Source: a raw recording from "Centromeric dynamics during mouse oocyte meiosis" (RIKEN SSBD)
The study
A collection of confocal time-lapses of mouse oocytes in meiosis, on SUMO, PIAS ligases, Sgo2 and PP2A at centromeres, and on centromeric cohesion.

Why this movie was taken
It is one of several recordings of oocytes expressing mNeonGreen-PIAS(dn)-Rec8f-CENP-C, a dominant-negative PIAS tethered to kinetochores through what is, by its name, a cleavable Rec8 fragment. Companion movies use a version named as non-cleavable (nc). This recording was not selected for what it shows and may be uneventful. Left panel: fluorescence, green for mNeonGreen on the fusion and magenta for H2B-mCherry (chromosomes), as a maximum projection of 10 planes 2.6 µm apart, so depth is lost. Right panel: transmitted light, middle plane only. The field is 30 µm wide, 0.119 µm per pixel. There are 147 frames about 6.02 min apart, from 0 to 879 min; 12 are missing and black. The stage at the first frame is not recorded, and no stimulus time is given. Whole-field jumps are probably the microscope re-centring. Images are smoothed (gamma 0.8), with one fixed contrast per channel, so a weak channel can show mostly background. Bleaching is uncorrected.

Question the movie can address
Where is the tethered fusion over time, and how do the chromosomes behave in an oocyte expressing it?

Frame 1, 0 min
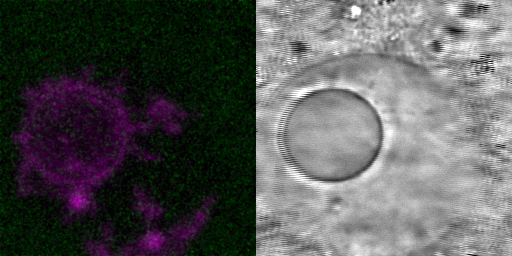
This is a fully grown mouse oocyte still arrested in prophase I, before nuclear envelope breakdown. Transmitted light shows an intact germinal vesicle, with part of its smooth border visible and a single large, dense nucleolus about 11 µm across inside it. H2B-mCherry shows decondensed chromatin wrapped around that nucleolus as a ring, with further clumps and strands out in the nucleoplasm and along what is probably the nuclear envelope. A largely complete ring resembles the surrounded-nucleolus state, which in other work marks transcriptionally quiet, meiotically competent oocytes. The brightest knots are probably clustered pericentromeric heterochromatin.

When arrest is released, Cdk1 activation normally dissolves the envelope, the chromatin condenses into 20 bivalents, and a spindle aligns them. At anaphase I, separase cleaves Rec8 on chromosome arms, while Sgo2-PP2A keeps centromeric Rec8 dephosphorylated and so protected, holding sister chromatids together until meiosis II. The fusion uses CENP-C to bring dominant-negative PIAS, a SUMO ligase, to kinetochores. The Rec8 linker should presumably let separase release it at anaphase.

The mNeonGreen channel shows no centromeric foci, but its diffuse signal is uneven: roughly twice as strong in the cytoplasm as in the nucleoplasm or nucleolus. The fusion is therefore probably already made and kept out of the nucleus by the intact envelope. Cytoplasmic autofluorescence could add to this difference, and centromeric amounts too dim for this contrast cannot be excluded.

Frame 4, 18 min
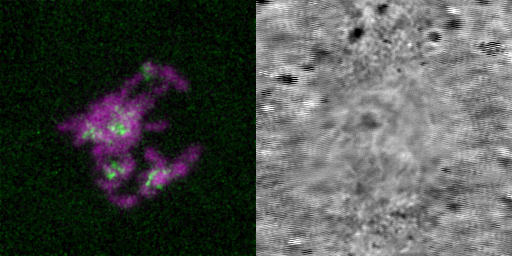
The oocyte has left prophase arrest: the germinal vesicle broke down between 6 and 12 min. At 6 min the nucleolus was still dense but slightly smaller and flattened on one side; by 12 min both it and the nuclear border were gone, probably because rising Cdk1 activity dismantled lamina, pores and nucleolar structure together. Having lost its spherical core, the perinucleolar chromatin collapsed into a compact mass and condensed into thicker, brighter H2B-mCherry strands, though separate bivalents cannot yet be resolved.

The fusion reached the chromatin just after breakdown, as faint patches at 12 min and bright clusters of foci by 18 min. Several foci per cluster fit centromeres still grouped in chromocentres. At 6 min the diffuse mNeonGreen signal was still about half as strong in the nuclear region as in the cytoplasm; by 12 min the two were equal. The envelope had therefore probably been holding back a cytoplasmic pool, which flooded in and was captured through CENP-C. Cell-cycle-dependent CENP-C binding could also contribute.

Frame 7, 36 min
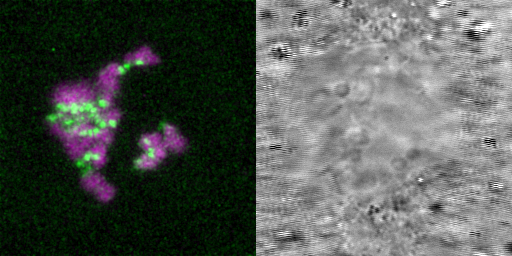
The bivalents are condensing further and their clustered centromeres are coming apart, so the oocyte has moved into early prometaphase I. The fusion brightened steadily on centromeres. Its clusters were still merged at 24 min, sharpened into rounder foci at 30 min, and by 36 min opened into rows of separate dots, with thick chromosome arms extending outward on both sides. Mouse chromosomes are telocentric, so this fits bivalents leaving shared chromocentres with their centromeres facing inward. Overlap in the projection hides individual bivalents.

Condensation probably stiffens the chromosomes while early microtubules start to pull or push them apart. In other mouse oocytes, microtubules assemble around the chromosomes at this stage; none are labelled here. Foci strung along a narrow neck between two chromatin blocks suggest one cluster is being stretched. A smaller chromosome group remains apart from the main mass in this projection.

Continued brightening suggests that CENP-C sites are still filling, and the foci give no sign of the linker being cleaved.

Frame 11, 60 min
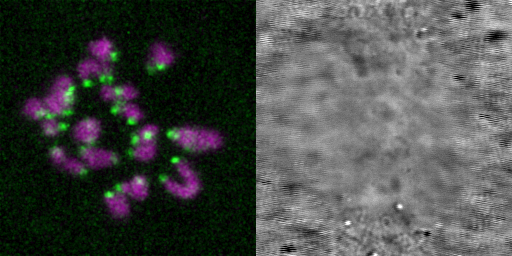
The chromosome mass has individualised into mostly separate bivalents, which now form a loose, hollow arrangement as prometaphase I proceeds. The outlying blocks came free first: the stretched neck had parted by 42 min, supporting the idea of a cluster being pulled apart. The main mass opened around a chromatin-poor centre between 48 and 54 min, and the whole set widened from about 16 to 23 µm by 60 min. Many fusion-marked centromeres face inward, with arms pointing outward.

In other mouse oocytes, chromosomes move to the surface of a microtubule ball and later form a prometaphase belt. Unlabelled microtubules probably fill this centre and push the arms outward, although the projection cannot distinguish a ring from a shell.

The smaller group resolved into two apparent bivalents. One is U-shaped, with a focus at each tip, as expected for homologous telocentric chromosomes joined by a distal chiasma. Arm cohesion therefore appears intact there, and the fusion remains centromeric, with no sign of release.

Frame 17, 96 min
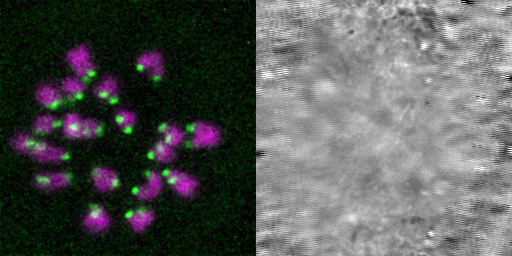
The oocyte remains in prometaphase I, and its chromosomes have finished separating from one another rather than spreading much further. The crowded group on one side opened between about 66 and 84 min, and roughly 18 to 20 bodies can now be counted, close to the expected 20 bivalents. The set widened only from about 23 to 25 µm, so the fast outward phase has slowed. The long body beside the U-shaped bivalent split into two by 84 min, each with its own fusion foci, so the earlier count of two bivalents in that outlying group was too low.

Many bivalents show paired foci facing the chromatin-poor centre, while a few carry foci at opposite ends without sharing an axis. Stable, collective biorientation is therefore not evident. The U-shaped bivalent became a compact oval with two close foci, probably through rotation and further condensation; the projection cannot separate these.

The fusion stays centromeric and homologues appear joined, giving no hint of separase activity.

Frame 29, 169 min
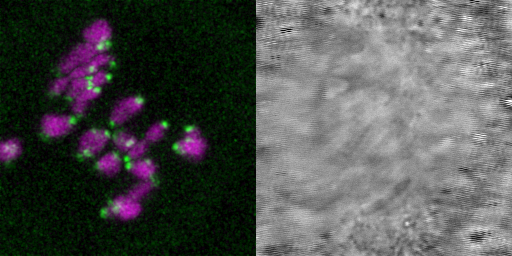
The bivalents are now coming under opposing pulls, as expected when the microtubule ball becomes a bipolar spindle. The chromatin-poor centre was lost between 108 and 132 min, and by 169 min most chromosomes lie in an uneven oblique band. A prometaphase belt turning edge-on could produce the same change, so the chromosomes need not all have moved inward.

Stretching is better evidence of spindle force. At 132 and 157 min a long, curved bivalent carries fusion foci at or near both ends, and by 169 min several bivalents lie roughly parallel, across the band, some with foci at opposite ends. Their homologous kinetochores are probably attaching to opposite poles while chiasmata and arm cohesion resist. Attachment is still being corrected or completed: at least two bivalents lie off the band, and others differ in orientation.

The fusion remains centromeric, and no homologue pair has visibly separated. Tethered PIAS(dn) has therefore not prevented apparent bipolar stretching, though without a control subtle effects cannot be judged.

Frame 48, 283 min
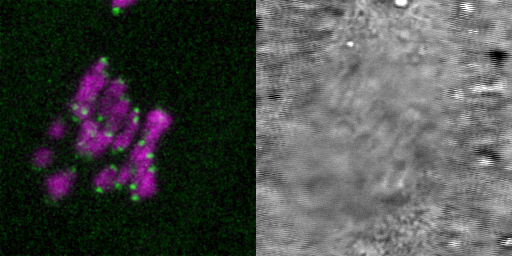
Most bivalents have become bioriented on a shared spindle axis, but the oocyte has not assembled a tight metaphase I plate. Between 187 and 247 min, many bivalents turned roughly parallel and lengthened into rods, several with fusion foci at opposite ends. This strengthens the case for a bipolar spindle: homologous kinetochores are probably pulled toward opposite poles, while chiasmata, held by arm cohesion, resist.

Alignment then stalled or partly loosened. At 265 and 283 min the bivalents remain staggered along the spindle axis, with bodies off the main group and one partly outside the field. Two small, dim bodies lie to one side at 283 min; they could be bivalents seen end-on or partly outside the imaged depth, or separated homologues, so premature separation cannot be called. A tilting spindle could also make the set look less ordered.

The fusion remains centromeric, but its foci have faded gradually, to about two thirds of their brightness near 100 min. A slow decline with no separated homologues fits bleaching or gradual turnover better than separase cleavage. There is no coordinated anaphase, and so no sign of full separase activation.

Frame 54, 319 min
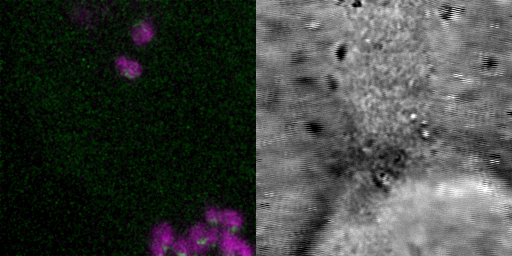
The oocyte has entered anaphase I about 5 h after germinal vesicle breakdown, early beside the 7-9 h reported for other mouse oocytes (PMC6168559). The chromosomes were one staggered group at 307 min. By 313 min they formed two sets whose centres lay about 15 µm apart, with trailing chromosomes leaving a gap of only about 2 µm; by 319 min about 17 µm was free of chromatin. The visible H2B-mCherry signal divided almost equally at 313 min. APC/C activation has presumably freed separase to cleave arm Rec8 and release the chiasmata, so tethered PIAS(dn) did not prevent homologue separation. One set now lies in a rounded region with a dark, indented border, probably the forming polar body.

Anaphase began without a tight plate. An apparent bivalent lay about 4 µm beyond the nearest chromosome at 307 min, consistent with the weak checkpoint response to a few misaligned chromosomes in oocytes (PMC3898714). At 313 min a body with about half its H2B signal lay just poleward of one set; this may be one of its homologues.

Fusion foci persist on many chromosomes at 313 min and, more weakly, on the visible set at 319 min. This could be partial separase release, but depth and bleaching also fit; complete immediate release is not seen.

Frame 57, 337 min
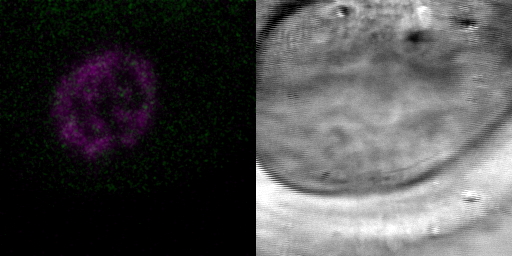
Cytokinesis seems to be well under way, and the recording has probably re-centred on the set of chromosomes going into the first polar body. This chromatin sits inside a smooth, rounded cell or lobe about 22 µm deep and at least 30 µm wide, large for a polar body, bordered by what look like perivitelline space and zona. The other set is out of view, so its entry into meiosis II cannot be followed here.

The separate condensed chromosomes have given way to a dim, patchy H2B-mCherry mass about 12 µm across with darker gaps. The chromatin may be loosening as Cdk1 activity falls; polar-body chromatin often decondenses, whereas the oocyte normally keeps its chromosomes condensed. Change this large within 18 minutes is fast, however, and no nuclear border is evident, so an end-on or poorly focused set could contribute.

Distinct fusion foci are gone, leaving faint specks. Separase cleavage could release the fusion, but H2B-mCherry has fallen to about half its earlier brightness at the same time, so loss of depth or focus can account for much of the disappearance.

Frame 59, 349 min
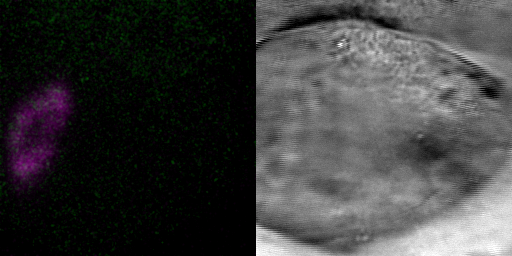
The segregated chromosome set is probably turning as a unit, with no sign of continued decondensation. The broad, round H2B-mCherry mass of 337 min is now a slanted oval with a darker centre. Its long axis is still about 12-13 µm, but it has narrowed to roughly 7 µm. A ring or disc of chromosomes seen nearly end-on and then more obliquely would do this, as the dividing cell and its spindle reorient. This weakens the 337 min suggestion of loosening chromatin, although compaction along one axis is also possible. Individual chromosomes remain unresolved, so their condensation state cannot be judged.

The surrounding cell or lobe has shifted or rounded up and is now about 25 µm deep, with granular cytoplasm beneath one side of its cortex. That is very large for a first polar body, so its identity is less certain than the previous note implied. No completed abscission is visible.

The fusion shows no discrete centromeric foci, only faint speckle, which fits release by separase but equally the poor focus.

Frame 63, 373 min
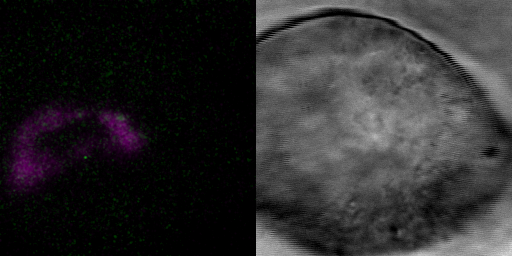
The segregated chromosomes now form a genuine ring that is widening, so tilt alone no longer explains their changing shape. H2B-mCherry keeps a dark centre through several views, which favours the ring over the disc suggested at 349 min. The ring's long axis is about 13 µm at 355 min, roughly 15 µm at 367 min and nearly 17 µm at 373 min. Tilt can shorten one axis of a ring in projection but cannot lengthen the other. By 373 min it looks like an arc, open or very faint on one side, with denser ends.

Telophase chromosomes in mouse oocytes often form a ring around the spindle pole. Chromosomes here may be spreading as that spindle end dismantles or remodels, though no microtubules are labelled. Blurring prevents a judgement on decondensation.

The surrounding lobe remains large, about 28 µm deep at 373 min, so its identity as polar body or oocyte stays unresolved. The fusion gives only faint haze over parts of the chromatin, without convincing centromeric foci; its release still cannot be separated from poor focus.

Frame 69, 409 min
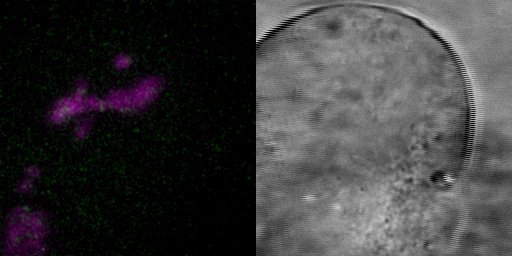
The chromosome set in view is probably being reorganised by meiosis II-like microtubules about 90 min after anaphase I. The H2B-mCherry ring stayed open at 379 min, looked folded at 385 min, and from 391 min appears as a bright band that grew from about 11 to 14 µm. A ring seen edge-on would give these dense ends and thin middle, so this need not be a true metaphase II plate. By 409 min small bodies lie on either side of it, perhaps unaligned chromosomes; single chromatids cannot be excluded.

The lobe holding the band has rounded up. Its free margin now curves with a radius of only about 14 µm, too tight for a whole oocyte, so it is probably a large first polar body. A notch at its base could be the cleavage furrow. A second set, about 18 µm from the band, is dimmer and more diffuse; it may be the oocyte's chromosomes lying out of focus, or loosening chromatin. Small bodies trail from it toward the band, possibly laggards.

Faint fusion foci are visible on the band's chromosomes at 385-403 min. H2B brightened too, so better focus may explain this as well as retained or reloaded fusion.

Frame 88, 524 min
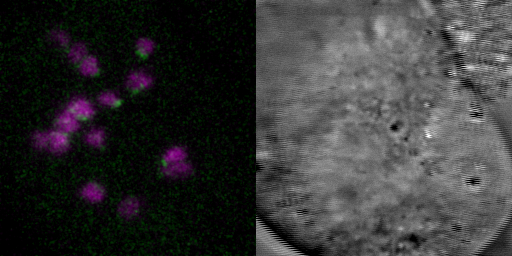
The probable polar body's chromosomes have spread apart into a prometaphase II-like scatter. The H2B-mCherry band lengthened from about 14 to 17 µm by 427 min, then by 446 min had broken up into separate, condensed bodies. They remain in shifting arrangements over roughly 20 µm at 524 min, with no coordinated anaphase. The earlier band was perhaps a ring seen edge-on, so this need not be the collapse of a formed plate; microtubules may simply be attaching to chromosomes that have left the telophase ring. Unstable attachment or a disorganised spindle could prolong the scatter.

Loss of centromeric cohesion could contribute, since single chromatids cannot biorient. About 14-15 bodies are visible, however, and one focus or a close pair at one end fits both dyads and chromatids.

The diffuse second set is no longer distinct, perhaps being out of view or overlapping the scatter. A sharp line crossed the base of the lobe at 421 min, as a membrane between two daughter cells would, and the notch then smoothed out; cytokinesis has therefore probably not failed, although regression cannot be excluded.

Fusion foci stand out more clearly from about 450-470 min. H2B and the diffuse mNeonGreen haze brighten alongside them, so improving focus explains this at least as well as reloading.

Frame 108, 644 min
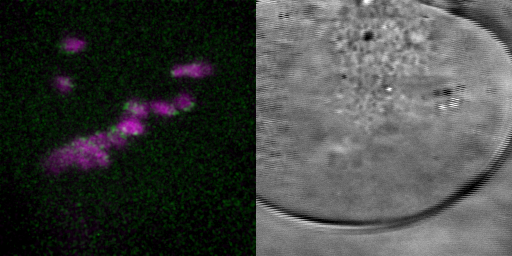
The probable polar body has partly regathered its chromosomes, so the scatter at 524 min was not a permanent loss of spindle control, but it still holds no stable metaphase plate. Between 542 and 602 min most bodies drew into a mass about 10 µm across, while small groups stayed roughly 15 µm away on two sides. The mass then appeared as a slanted band by 626 min, extending into a chain nearly 20 µm long by 644 min, with a few bodies still off it. Microtubules are probably congressing most chromosomes without holding them all; a rotating, tilted array could also narrow the band.

No coordinated separation occurs, fitting a continued meiosis II-like state. Fusion foci persist, with a close pair on one body at 626 min suggesting a dyad, so cohesion need not be lost everywhere; single chromatids among the outliers remain possible.

A cortical notch and bulge at 602 min had relaxed by 644 min, perhaps a transient contraction, though a changed optical section could contribute.

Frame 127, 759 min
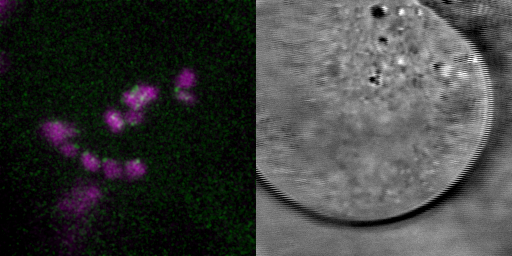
The probable polar body has lost the partial alignment of 644 min, so its spindle still cannot hold the chromosomes together. The chain broke up by 662 min. By 698 min most bodies lay in two loose groups, about 9 µm apart by 759 min, while a third group drifted from about 11 to 19 µm from the nearest cluster and largely left the field. At roughly 0.1 µm/min, with continued regrouping, this is unlike the fast anaphase I. A multipolar or fragmenting spindle could do this, as could unstable attachments.

Fusion foci persist on the condensed bodies, with no sign of renewed separase release. At 759 min an outlier appears as two bodies with foci between them, fitting a dyad with splayed arms and joined centromeres, but also two neighbouring chromosomes.

A dim, diffuse H2B-mCherry patch without foci became clear near the cortex, probably the other chromosome set coming into the imaged depth. The lobe around the scattered bodies is a sharply outlined, rounded cell about 30 µm across, polar-body-like though large. The patch overlaps its outline, so it probably belongs to the oocyte above or below it, although the projection cannot exclude shared cytoplasm.

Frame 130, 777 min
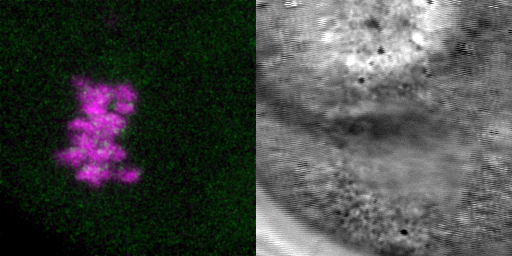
The oocyte proper has come into view and seems to hold a compact metaphase II-like plate, beside the large rounded polar body with its scattered chromosomes. As the field and probably the focus shifted, the foci-free patch resolved into bright condensed chromosomes by 765 min, so it had probably been out of focus; congression itself was not seen.

By 777 min the plate is about 13 µm long and 8 µm wide, within granular cytoplasm beneath a broader cell margin, while the polar body shows only as a bright, out-of-focus rounded shape beside it. Many bodies lie across the plate, as dyads with sister kinetochores pulled toward opposite poles would, although some protrude and the edges are ragged. This argues against wholesale loss of centromeric cohesion, though single chromatids cannot be excluded.

Fusion foci lie within the plate, so fusion is also present here after anaphase I, through retention or reloading. They are dim beside the H2B-mCherry signal, which is now brighter than at any earlier stage.

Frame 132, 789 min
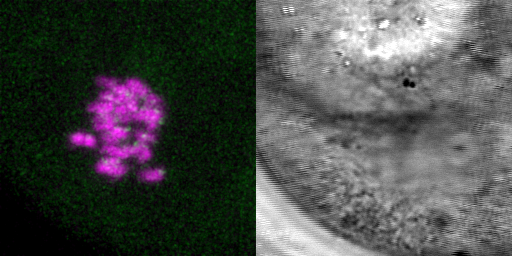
The oocyte's metaphase II-like plate is losing its neat edge, with individual chromosomes leaving it, but there is no collective anaphase II. One body that protruded at 777 min was just separated by 783 min and now lies apart as a two-lobed body about 3 µm long. On the opposite side, another drew away mainly between 783 and 789 min, opening a gap of just under 1 µm. This second body carries a fusion focus toward its outer end, as expected if its kinetochore leads it poleward. Both could be dyads with faulty attachments or single chromatids after local cohesion loss; the two lobes of the first fit sister chromatids still held together, but also two neighbours.

The main set has broadened from about 8 to 9 µm and shows gaps inside. Tilting of a ring-like plate, as the spindle turns, would explain this, though loosening is possible. Fusion foci remain dim but present within it, giving no sign of general separase release.

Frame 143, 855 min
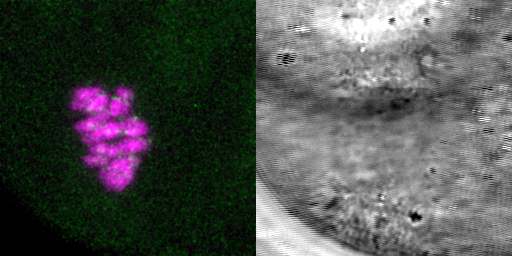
The oocyte's meiosis II spindle is holding its chromosomes together, so the departures at 789 min were temporary excursions rather than the start of plate loss. The two-lobed outlier is no longer separate by 795 min. The body on the opposite side is still about 1 µm away at 795 min, touches the margin again from 801 min and blends into the set by 819 min; small protrusions seen at the other end at 813 min also disappear. Microtubules are probably still correcting attachments and recapturing these chromosomes, although rotation of the set could hide an outlier in projection.

The set stays about 13 µm long with no progressive parting over 66 min, which fits metaphase II arrest. It is usually 8-9.5 µm wide, but at 837 min it opened to about 11 µm around a chromatin-poor gap and closed again within one frame. A tilted, ring-like plate rocking with the spindle would do this, and would also give the two columns sometimes seen; imperfect congression could add to them. One end tapers by 843-855 min.

Fusion foci lie both inside and along one edge, not on two opposite leading edges as expected for anaphase II. They are dim but hold a steady brightness throughout, giving no sign of renewed release.

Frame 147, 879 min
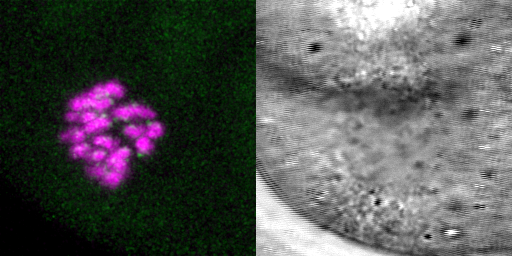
The oocyte ends the recording still in meiosis II, about 9.5 h after anaphase I, with its chromosomes together and no anaphase II. The set broadened from about 9 to 12 µm, mainly after 861 min, while staying about 13 µm long, and a chromatin-poor gap opened inside it. This repeats the brief opening at 837 min, so a tilted, ring-like plate turning toward face-on is the likelier cause. The gap is off-centre, however, and three or four bodies lie loosely along its far side, so local loosening may contribute. One two-lobed body jutted out at 873 min, with foci on its lobes, then appeared back among its neighbours by 879 min; it could be a dyad or two adjacent chromosomes.

Roughly 15-18 bodies are now resolvable, fitting overlapping dyads better than about 40 freed chromatids. Fusion foci persist, several bordering the gap. PIAS(dn) therefore allowed homologue separation without obvious wholesale cohesion loss here, but without an oocyte lacking the fusion, the imperfect alignment cannot be attributed to it.

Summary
Mouse oocytes release Rec8 cohesion in two steps: on chromosome arms at anaphase I, then at centromeres at anaphase II. This oocyte began in prophase I, and its germinal vesicle broke down between 6 and 12 min. Chromatin condensed, the fusion collected at centromeres by 18 min, and bivalents individualised by about 96 min. From 132 min, probable spindle pulling stretched them, but no tight metaphase plate formed. Homologues parted between 307 and 313 min, in nearly equal sets, presumably because APC/C freed separase to cleave arm Rec8. One set, probably in a large polar body about 30 µm across, formed a ring, then scattered, regrouped and scattered again until about 759 min. From 765 min the other set, probably the oocyte's, came into focus as an untidy metaphase II-like plate. A few chromosomes strayed and apparently rejoined it; at 879 min the set remained together, without anaphase II.

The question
The movie answers partly. The fusion is absent from centromeres at 0 min, its diffuse signal mostly cytoplasmic, then stays at centromeres from 18 to 307 min while fading by nearly half. A non-cleavable companion that never divides fades similarly, so this decline needs no separase. Foci persist on separated chromosomes at 313 min. Their loss at 337-349 min and return from 385 min largely follow H2B brightness, so focus explains much of both. Foci remain dim on the oocyte's plate to 879 min, but a non-cleavable companion also ends with dim foci, so separase release is not shown. Bivalents stretch, homologues separate, and a ragged plate persists without obvious wholesale cohesion loss. The companions all carry a tethered fusion, so whether PIAS(dn) causes the imperfect alignment cannot be answered.

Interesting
First, anaphase I began about 5 h after germinal vesicle breakdown. Three companions took about 7-8 h, a fourth had not divided after 13 h, and 7-9 h is reported elsewhere (PMC6168559). It began with an apparent bivalent about 4 µm beyond the group. Weak checkpoint signalling could explain this, as could variation between oocytes. Timing is certain, cause is not. Compare matched oocytes without the fusion, with Mad2 and securin reporters and checkpoint inhibition.

Second, the probable polar-body chromosomes stayed condensed and kept regrouping for hours, with fusion foci. A companion with the cleavable fusion shows similar scattered, condensed chromosomes in what looks like its polar body, so this is not unique to this oocyte. Polar bodies may inherit enough Cdk1 activity and spindle material to stay meiotic. Confidence is moderate, because cell identity is inferred. Image the whole oocyte with membrane, tubulin and Cdk1 reporters.

Third, the envelope probably keeps the fusion from chromatin: diffuse mNeonGreen was about twice as strong in cytoplasm as in the nucleus, equalised by 12 min, and foci followed by 18 min. Autofluorescence and cell-cycle-regulated CENP-C binding could contribute. The timing is firm, the mechanism likely but unproven. Add a nuclear localisation signal while holding oocytes in prophase.

